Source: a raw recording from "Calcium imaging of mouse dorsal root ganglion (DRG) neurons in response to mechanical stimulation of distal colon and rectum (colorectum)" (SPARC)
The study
The authors image dorsal root ganglia (DRG, clusters of sensory nerve cell bodies) ex vivo, still connected to the colorectum, while stimulating the gut mechanically (distension, mucosal shear) and chemically, to learn which afferents respond and where they lie.

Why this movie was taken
It is one of many recordings across ganglia, mice and stimuli, not chosen for its content. It shows the T12 DRG of a male mouse, 18.1 weeks, zymosan group (not explained in the record). VGLUT2 sensory neurons express GCaMP6f, brighter when calcium rises; widefield. The file name indicates mucosal shear (fluid flow along the colorectal lining); onset times are not recorded. Top: fluorescence, reduced in size. Bottom: the same field, aligned, each spot's rise over baseline relative to its surroundings (black none, white 4%), lightly smoothed; it hides field-wide changes, and movement, focus shifts or debris can light it up. 175 frames, 0 to 34.8 s as stated, one kept in 12, so brief events can be missed; the record's frame rate and pixel size do not fit this file. Scale unknown. Only a small share of the neurons serve the colon.

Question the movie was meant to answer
Do any neurons in this ganglion change calcium during colorectal mucosal shear, and if so, where and when?

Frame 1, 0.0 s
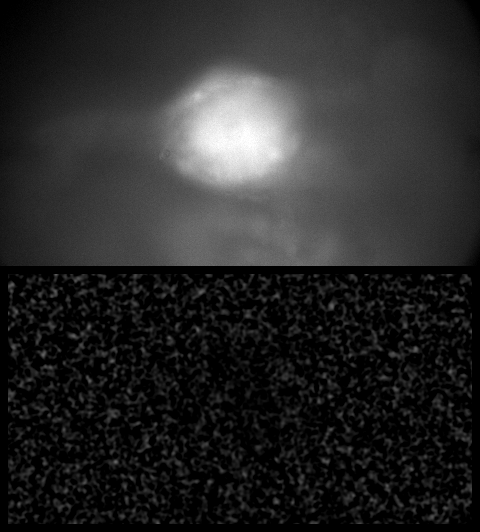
The bright rounded mass is the T12 dorsal root ganglion, a cluster of sensory cell bodies whose axons still run to the colorectum. Each neuron is pseudounipolar: one branch ends in peripheral tissue and the other enters the spinal cord. From other work, colonic afferents at this level travel mainly in the splanchnic nerves. Fluid shear on the lining should deform sensitive endings and open mechanically gated channels, either directly or through signals from the epithelium. If spikes then reach the soma, voltage-gated calcium channels admit calcium and GCaMP6f brightens, lagging the spikes and fading over a second or so. Zymosan is used elsewhere to sensitise colonic afferents, but its role here is not stated.

At this moment the ganglion appears at rest. Its glow is probably resting GCaMP6f fluorescence summed through many stacked VGLUT2 neurons plus tissue autofluorescence, so single somata are mostly blurred together and brightness alone does not mean activity. A faint band leaving one side may be a root or nerve. The rise map holds only fine speckle, weaker over the ganglion, where more light makes the relative noise smaller, and no soma-sized spot stands out. No neuron is detectably active relative to its neighbours, and whether shear has begun is unknown.

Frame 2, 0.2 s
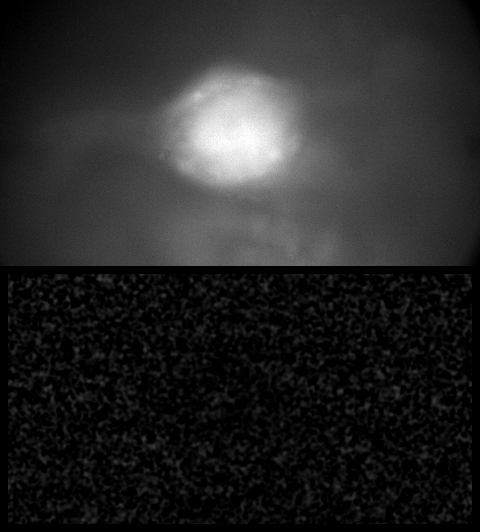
The ganglion's neurons stay quiet over this interval: no soma-sized patch rises above its surroundings, and the ganglion keeps its outline and resting glow. The speckle in the rise map has rearranged and become fainter everywhere, outside the ganglion as much as over it. That points to camera noise rather than calcium falling in any cell.

Two tenths of a second is still long enough to be informative. In other work GCaMP6f begins to brighten within tens of milliseconds of a spike burst, so a neuron that had started firing strongly just after the first frame would probably already be brightening. A single spike in a deep soma could still go unseen, because its small signal would be diluted by out-of-focus light from the cells stacked around it. The silence therefore fits either shear not yet having begun or no responsive afferent being visible here, and these frames cannot separate the two.

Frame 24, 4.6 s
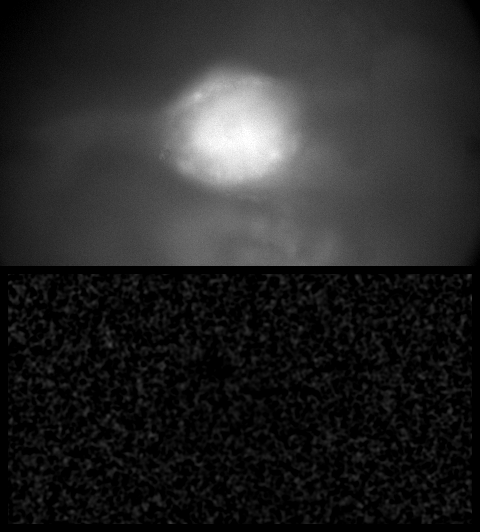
The ganglion's neurons remain quiet through these 4.4 seconds: no soma-sized spot inside its outline rises and persists in the rise map, and the resting glow keeps its pattern. The faint specks that appear do not stay in place and are commonest outside the ganglion, so they fit noise rather than calcium entry.

This longer silence says more than the last one. A neuron firing repeatedly would load its soma with calcium faster than pumps and exchangers clear it, so GCaMP6f signal should build over seconds and survive the gaps between frames. No superficial neuron seems to have begun such a discharge. Isolated spikes, weak deep cells, or a neuron already firing steadily and absorbed into the baseline could still be missed. Probably this is a pre-stimulus period, or shear is not recruiting any detectable cell here; without an onset time, it cannot be called a failure to respond.

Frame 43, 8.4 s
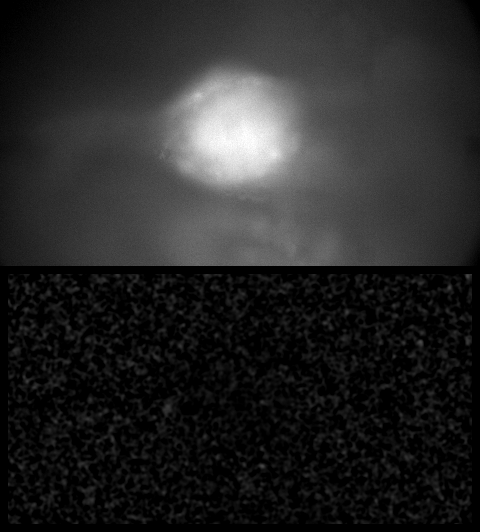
The whole preparation starts to shake within this interval, while the ganglion's neurons show no sustained calcium rise. From 6.6 s the ganglion, the possible root and the tissue beside it jump back and forth together, by up to about 1% of the ganglion's width between kept frames, after more than six seconds of near stillness. Something mechanical has probably been switched on. Shear flow is the obvious candidate, and in other recordings of this dataset, with shear or distension, movement likewise begins after several still seconds. A pump or bath disturbance without effective flow over the lining would look the same, so this is a likely rather than proven stimulus onset.

No soma answers promptly: no patch builds inside the ganglion by 8.4 s. From other work, mucosal afferents are silent at rest and fire a brief burst when the lining is lightly stroked [PMC6288476]. One faint patch flickers on the ganglion's margin beside a small particle, where the possible root leaves, weakly at 5.2 to 5.6 s and again at 8.4 s. It sits on a steep bright edge in moving tissue, so displacement is its likeliest cause.

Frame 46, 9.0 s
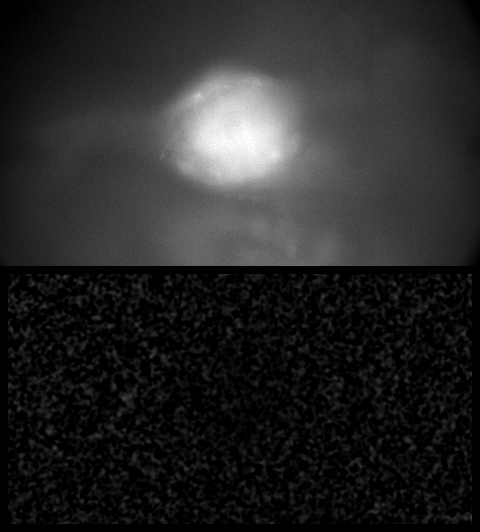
The ganglion's neurons remain without a sustained response while the preparation goes on shaking, now more than two seconds after the movement began. The marginal candidate of 8.4 s is weaker at 8.6 s and cannot be told from the speckle by 8.8 s. A soma loaded by a spike burst should dim more smoothly: in other ex vivo DRG recordings, GCaMP6f takes one to two seconds to return to baseline [PMC6513768]. The possible root is displaced slightly one way at 8.4 s and back the other way by 9.0 s, so a moving edge explains the patch better than calcium entry.

Another faint patch lies just outside the same margin at 8.8 and 9.0 s, over or beside the possible root. Few cell bodies should lie there, and it appears as the root swings back. Calcium entering a bundle of axons is conceivable, but movement fits better. No neuron is convincingly recruited by 9.0 s.

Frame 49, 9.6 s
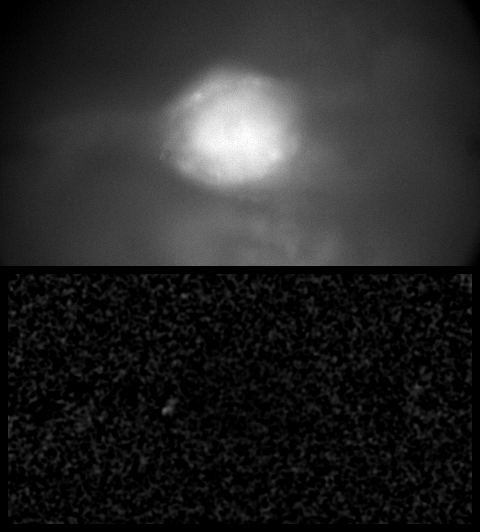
The ganglion as a whole stays quiet, and the signal that returns at its margin moves with the possible root rather than behaving like a cell. Nothing stands out there at 9.2 s; a patch appears at 9.4 s and peaks at 9.6 s at about 1%, well above the surrounding speckle though still far below the 4% scale. Growth in one fixed place argues against chance noise, and a superficial neuron firing a short burst could do this as calcium enters its soma faster than it is cleared.

Movement explains it better. The possible root is displaced at 9.4 and 9.6 s, at the same time as the patch, and the whole preparation is still shaking. The patch is small, uneven and oblique, lies beside the particle on a steep bright edge, and lacks the rounded outline of a soma. If it follows the root again when the root next moves, a neuron there becomes improbable.

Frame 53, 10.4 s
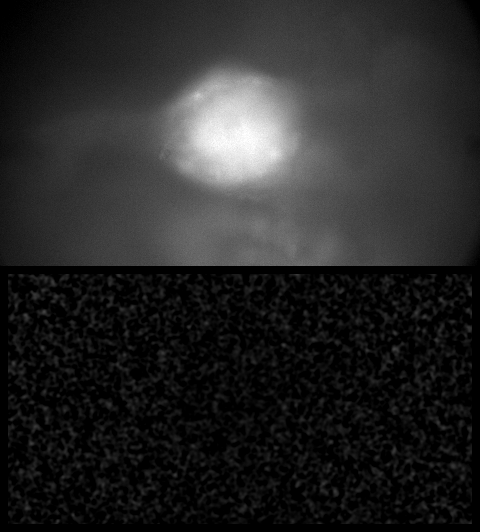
The ganglion's neurons remain quiet through 10.4 s, and the marginal signal ends as the possible root returns toward its usual position. The patch stays strong at 9.8 s, is weaker at 10.0 s, and is near the speckle by 10.2 s. A brief spike burst could also rise over two frames and fade over the next few, but the root's displacement rises and relaxes over the same frames, so movement of the root and the edge beside it accounts for the whole episode.

The fade takes about half a second, quicker than the one to two seconds GCaMP6f usually needs in DRG somata [PMC6513768], and the patch never becomes rounded. A weaker patch at 9.8 and 10.0 s beyond the opposite margin, where somata are unlikely, also fits general movement. The preparation is still shaking, so if that reflects flow along the lining, nearly four seconds of it have recruited no detectable neuron here.

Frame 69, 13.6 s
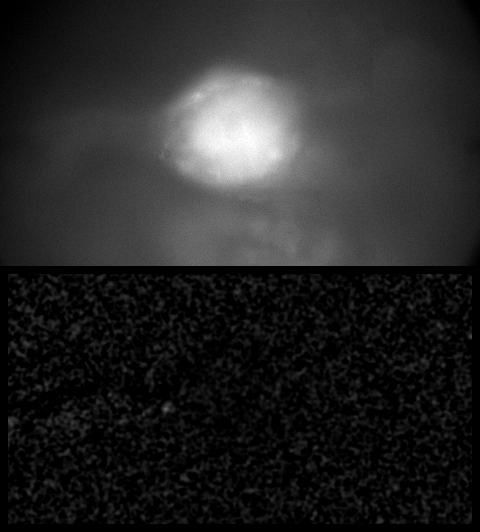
The attached root or nerve makes the clearest movement, while one place inside the ganglion may be starting to admit calcium. At 13.6 s a faint, broad rise appears along one flank of the possible root while the rise map goes darker along the other. Calcium entering axons should brighten the bundle without that paired darkening, so the root has shifted relative to the ganglion. The patch on the ganglion's margin lights up at the same moment, as it did with the root's earlier displacement, which points to a moving edge and not to a soma. The whole preparation has been shaking for seven seconds, so this is a larger swing within continuing movement and no new stimulus onset need be assumed.

Inside the cell-body mass, in the half away from the root, a faint diffuse lift begins at about 13 s and is only just above the noise by 13.4 s. It differs from the root in having no dark partner, but it is too weak to call a responding neuron.

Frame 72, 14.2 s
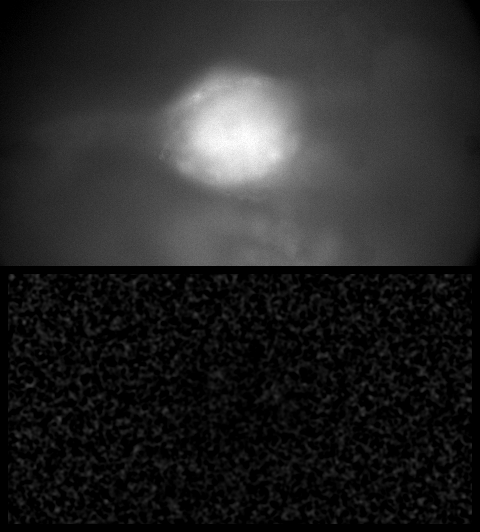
The attached root or nerve settles back toward its earlier position, while the faint lift inside the ganglion stays. The rise along one flank of the root and the darkening along the other weaken together at 13.8 s and are gone by 14.0 s. Calcium leaving axons would not be expected to restore a darkened flank at the same time, so a displacement that relaxes within about 0.4 s fits better. The patch on the ganglion's margin weakens with it, which again ties it to the root's movement. Fluid flow, gut contraction or a shaking bath could all move this tissue.

Within the cell-body mass, the diffuse area in the half away from the root remains slightly above the noise at 14.2 s. It did not fall back when the root did, so it is not simply the same displacement. A soma beginning to fire slowly could look like this, its signal blurred by overlying cells, but it has no clear outline yet.

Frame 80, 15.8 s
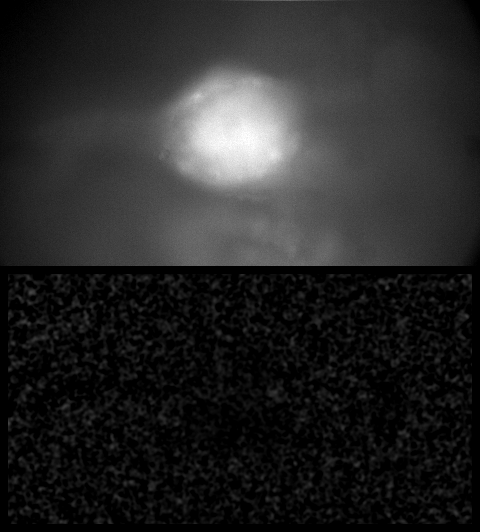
One place inside the ganglion now brightens and stays bright, making it the best candidate for a neuron so far. It lies within the cell-body mass, in the half away from the possible root. It grows from the faint lift near 13 s to a compact patch of about 0.7% at 14.8 s, then continues a little weaker through 15.8 s while the surrounding speckle rearranges. A soma firing at a low rate could do this, each calcium entry adding to the last. The rise is weak and takes well over a second, whereas in other DRG work single spikes usually lift GCaMP6f by more than 3% [PMC6513768]; a deep cell diluted by out-of-focus neighbours is possible.

The root and the marginal patch behave differently. The patch returns at 14.8 s with a dark strip along the root, weakens, and is lost by 15.8 s; the strip returns at 15.6 s. The root is still shifting on and off, but the interior patch holds its level between swings, so movement explains it poorly.

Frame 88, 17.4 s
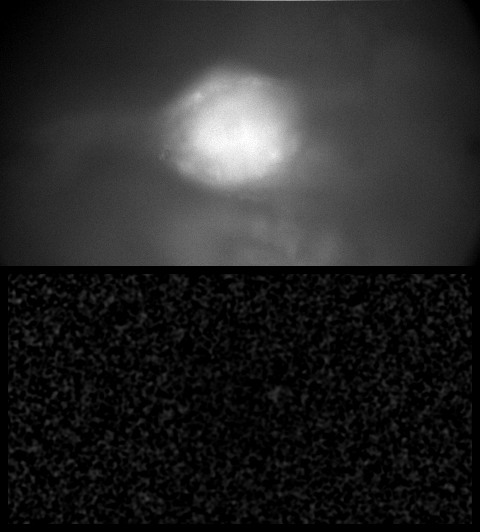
A single neuron inside the ganglion is the best explanation for the interior rise, although a weak one. The patch is lower at 16.0 s, as bright at 16.4 and 16.6 s as at its first peak, then slightly fainter but in the same place through 17.4 s, while the speckle around it keeps rearranging. A soma receiving spikes at a low or irregular rate could do this: each small calcium entry adds to the last before pumps and buffers clear it, so GCaMP6f stays slightly raised with modest swings.

The preparation is still shaking, but the patch does not follow those jumps, has no dark partner, and persists while the possible root shows no clear paired brightening and darkening. Tissue displacement is therefore a poor explanation. A slow local focus change is still possible, because the rise is only about 0.6 to 0.8%. It began some six seconds after the shaking did, too late for a simple burst at flow onset; it could be a delayed response or spontaneous firing, and nothing identifies the cell as colonic.

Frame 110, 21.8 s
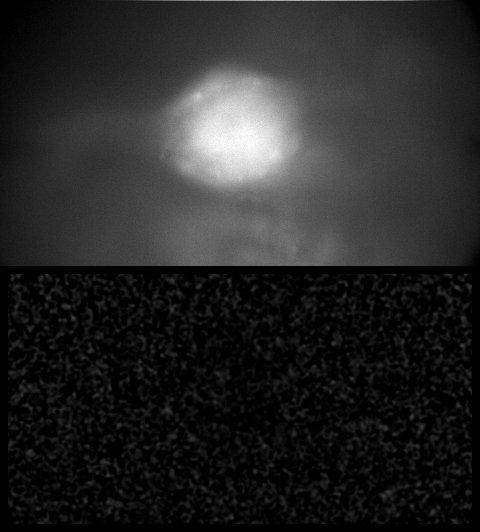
The neuron proposed inside the ganglion loses its calcium rise over two to three seconds. Its patch is fainter by 18.2 to 19.0 s and only doubtfully above the speckle from 19.4 s onward. If it was a soma firing slowly, its spikes have probably become too sparse to keep calcium raised, and pumps and buffers have brought GCaMP6f back toward baseline. In other DRG recordings GCaMP6f returns within one to two seconds of a spike [PMC6513768], so a dwindling discharge would fit. A slow focus change that reversed could look alike, but the preparation shakes on with no matching change, so the cell remains a reasonable candidate.

The margin patch beside the particle reappears at 18.8 s, together with a brief displacement of the root, and is gone by 19.2 s; another weak flicker at 21.6 and 21.8 s also accompanies a small root movement. These remain edge movement. No neuron is firing detectably at 21.8 s, although the mechanical disturbance continues.

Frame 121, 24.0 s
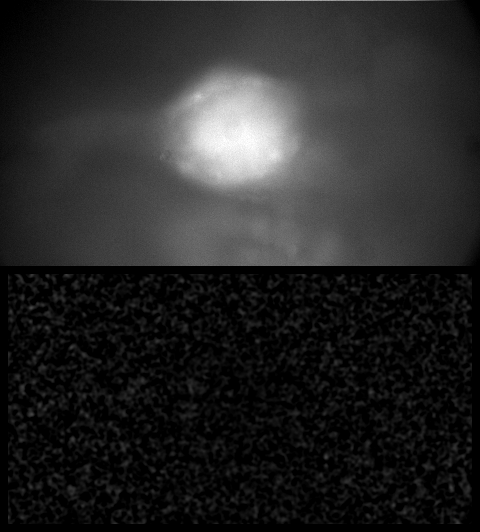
A second place inside the ganglion begins to brighten at the end of these 2.2 seconds. The first candidate, in the half away from the possible root, does not rise again. In the half nearer the root, a small area lifts from about 23.2 s and stays above the speckle through 24.0 s. A soma starting to fire should brighten gradually there as calcium entry outpaces clearance, but the signal is still weak and broken and could yet prove to be noise.

The tissue is not steadier than before: the ganglion, root and neighbouring tissue still jump between frames by as much as earlier in the shaking, now more than seventeen seconds after it began. Only the root's own slower swings, seen as paired brightening and darkening, are absent. Because the new area lies inside the ganglion and not on its steep edge, and keeps its place through the jumps, shaking alone does not readily explain it. Neither interior rise followed promptly on the start of the movement.

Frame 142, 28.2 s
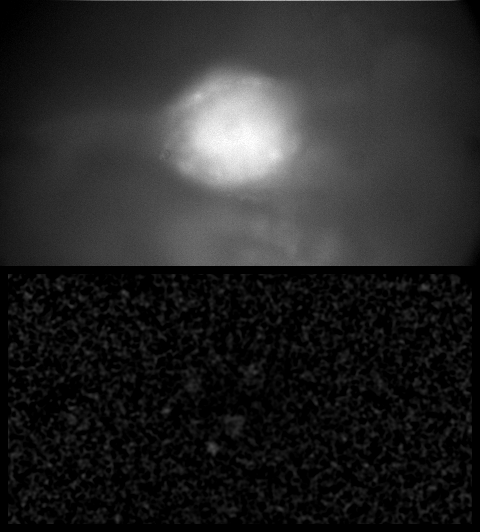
Several places within the ganglion now brighten in turn, the most widespread change so far. The area nearer the root becomes compact, peaks near 0.9% at 24.6 s, weakens through 26.8 s, drops into the speckle by 27.6 s and is faintly back at 28.2 s. A second patch, just inside the ganglion's margin roughly a quarter-turn from the root, starts near 25.6 s, climbs over more than a second to about 1.2% at 27.2 s, and then eases. A small interior rise on the far side from it peaks at 27.8 s, and a broader one near the ganglion's middle builds from 27.6 s.

Staggered onsets in fixed, rounded places suit separate somata firing weakly, the broad one perhaps deep and out of focus. The shaking continues, but these places do not rise and fall with it, and no comparable patches appear outside the ganglion. A slow focus change could still contribute, most easily at the margin. In other work single spikes usually give more than 3% [PMC6513768], so these would be faint or deep cells; they come 17 to 21 s after the shaking began, and recruitment by shear is unproven.

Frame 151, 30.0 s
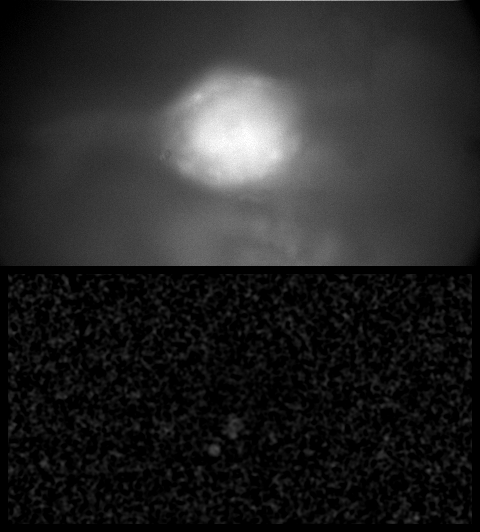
The preparation stops shaking, yet two places in the ganglion keep their raised signal, which strengthens the case for neurons over movement. The frame-to-frame jumps die away between 28.6 and 29.0 s, about 22 s after they began, and ganglion, root and neighbouring tissue become still together. If the shaking marked the flow, the flow has probably ended. The rise nearer the root weakens and cannot be told from the speckle by 29.4 s, and the one on the far side fades by 29.8 s. The patch at the margin holds at 0.8 to 0.9% and is compact and rounded at 30.0 s, as one superficial soma would be. The broader interior rise also holds, perhaps from a deeper cell.

Repeated spikes could keep calcium up this long, because each entry arrives before the last is cleared. The ganglion has settled slightly off its average position, by less than half a percent of its width, which could add a little to the marginal patch on its steep edge but accounts for only a small part of it. Firing that outlasts the shaking could be after-discharge or spontaneous.

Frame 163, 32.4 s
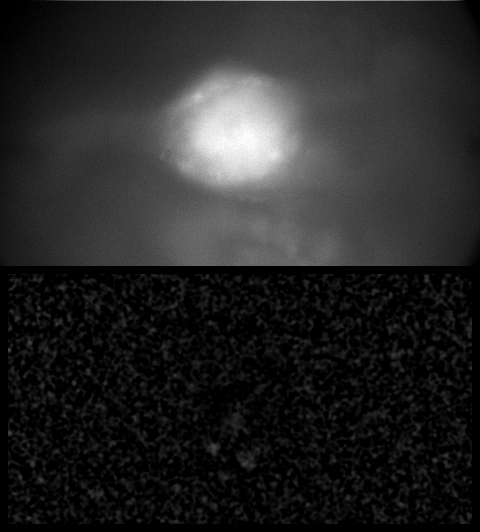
The two raised places in the ganglion weaken and recover without ever fully agreeing with each other, and a third appears. The marginal patch falls to a little over half its strength at 30.4 s, recovers partly at 31.0 s, dips again at 31.6 s and is strong from 32.0 s; it never quite returns to baseline. The broad interior rise instead holds until 30.8 s, sinks close to the noise at 31.6 s and comes partly back. The place nearer the root brightens again briefly at 30.8 to 31.2 s. A further patch, farther along the margin at or just outside the cell bodies, flickers at 31.0 s and is clear at 32.4 s.

The preparation is now nearly still, so shaking cannot be switching these places on and off. Separate somata firing irregularly could do so. A slow drift of the ganglion does accompany the dip of the broad rise and may explain part of it, and the newest patch lies where bright tissue meets the edge, so movement stays likely there. The marginal patch follows neither and is the better neuronal candidate.

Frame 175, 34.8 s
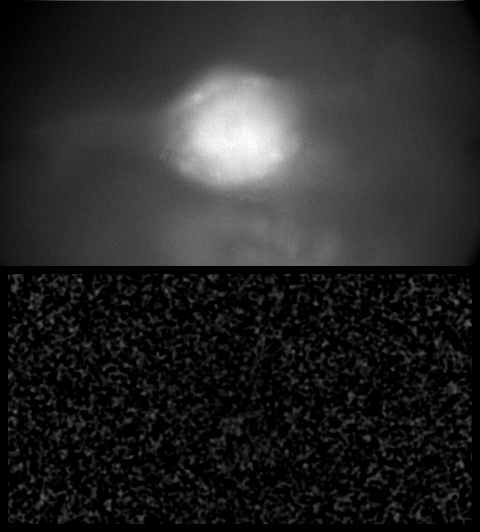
The ganglion ends the recording with its late signals weakening separately, in tissue that is nearly still. The marginal patch stays strong to 33.0 s and then declines steadily, to about half by 34.8 s, as a soma clearing calcium after its spikes thin out would do. The broad interior rise sinks near the noise at 33.2 s, climbs again from 34.0 s and is still slightly raised in the final frame, under coarser noise. The patch farther along the margin is brightest near 32.6 s and then lingers weakly.

These courses overlap without matching, so they suggest neither one moving tissue nor a shared rhythm. Separate weakly firing somata are plausible for the marginal and broad rises; slow drift may shape the broad one, and the edge patch could still be movement.

Overall, no neuron brightens promptly when the shaking starts at 6.6 s. A few candidates rise later, by about 1% or less, and two outlast its end at 28.6 s. They may be weak or deep neurons, evoked late or firing spontaneously, and none can be identified as colonic. Fainter or briefer responses could have been missed.

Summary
Sensory neurons in this T12 ganglion send one axon branch to the periphery, a few to the colorectum, and another to the spinal cord. Shear should deform colonic endings; spikes reaching the soma would then admit calcium and brighten GCaMP6f. The ganglion, possible root and neighbouring tissue are nearly still until 6.6 s, then shake together, by up to about 1% of the ganglion's width, until about 28.6 s; this probably marks the stimulus. No soma brightens at its start. Flickers on the margin beside a particle (8.4, 9.4 to 10.0, 13.6, 14.8, 18.8 s) follow displacements of the root and are not neuronal. One interior place, in the half away from the root, rises from about 13 s, stays up from 14.6 to 19 s and fades. Another, nearer the root, peaks at 24.6 s. A patch just inside the margin climbs from 25.6 s to about 1.2% at 27.2 s, and a broad interior rise follows from 27.6 s. Both outlast the shaking and fluctuate separately to the end.

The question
The movie gives a tentative answer. A few places inside the ganglion change in ways that movement explains poorly: the interior spot at 13 to 19 s, the one nearer the root at 23 to 27 s, and the marginal and broad central rises after 25.6 s. They keep their places, do not follow the shaking, and have no counterparts outside the ganglion. They are weak and slow, however: about 0.6 to 1.2%, over a second or more, against the usual 3% or more per spike in similar recordings [PMC6513768] and about 2 to 6% in clearer cells elsewhere in this dataset. The first begins some six seconds after the shaking, unlike the brief burst mucosal afferents give to stroking [PMC6288476]. So no prompt shear response is seen; delayed responses or spontaneous firing are possible, nothing identifies a colonic neuron, and weak, brief or ganglion-wide responses could be missed.

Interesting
1. Candidate neurons rise one after another, most of them late in the shaking. They could be weak or deep somata recruited slowly, perhaps through signals from the epithelium, or spontaneous activity. Confidence is low to moderate. Unskipped recordings at several focal depths, repeated timed shear and sham trials, and silencing of the colonic nerve would test this.

2. The shared shaking from 6.6 to 28.6 s looks switched on and off, and similar movement follows a still period in other recordings of the dataset. It is probably the flow or its pump, but a vibrating bath is possible. Logging flow alongside tissue position, with the pump running but bypassing the gut, would separate them.

3. The marginal and broad central rises persist after the shaking stops and do not fluctuate together. After-discharge in separate cells is one reading; slow drift may add to the broad one. A calcium-insensitive reference fluorophore would decide: movement should change both signals, calcium only GCaMP6f.

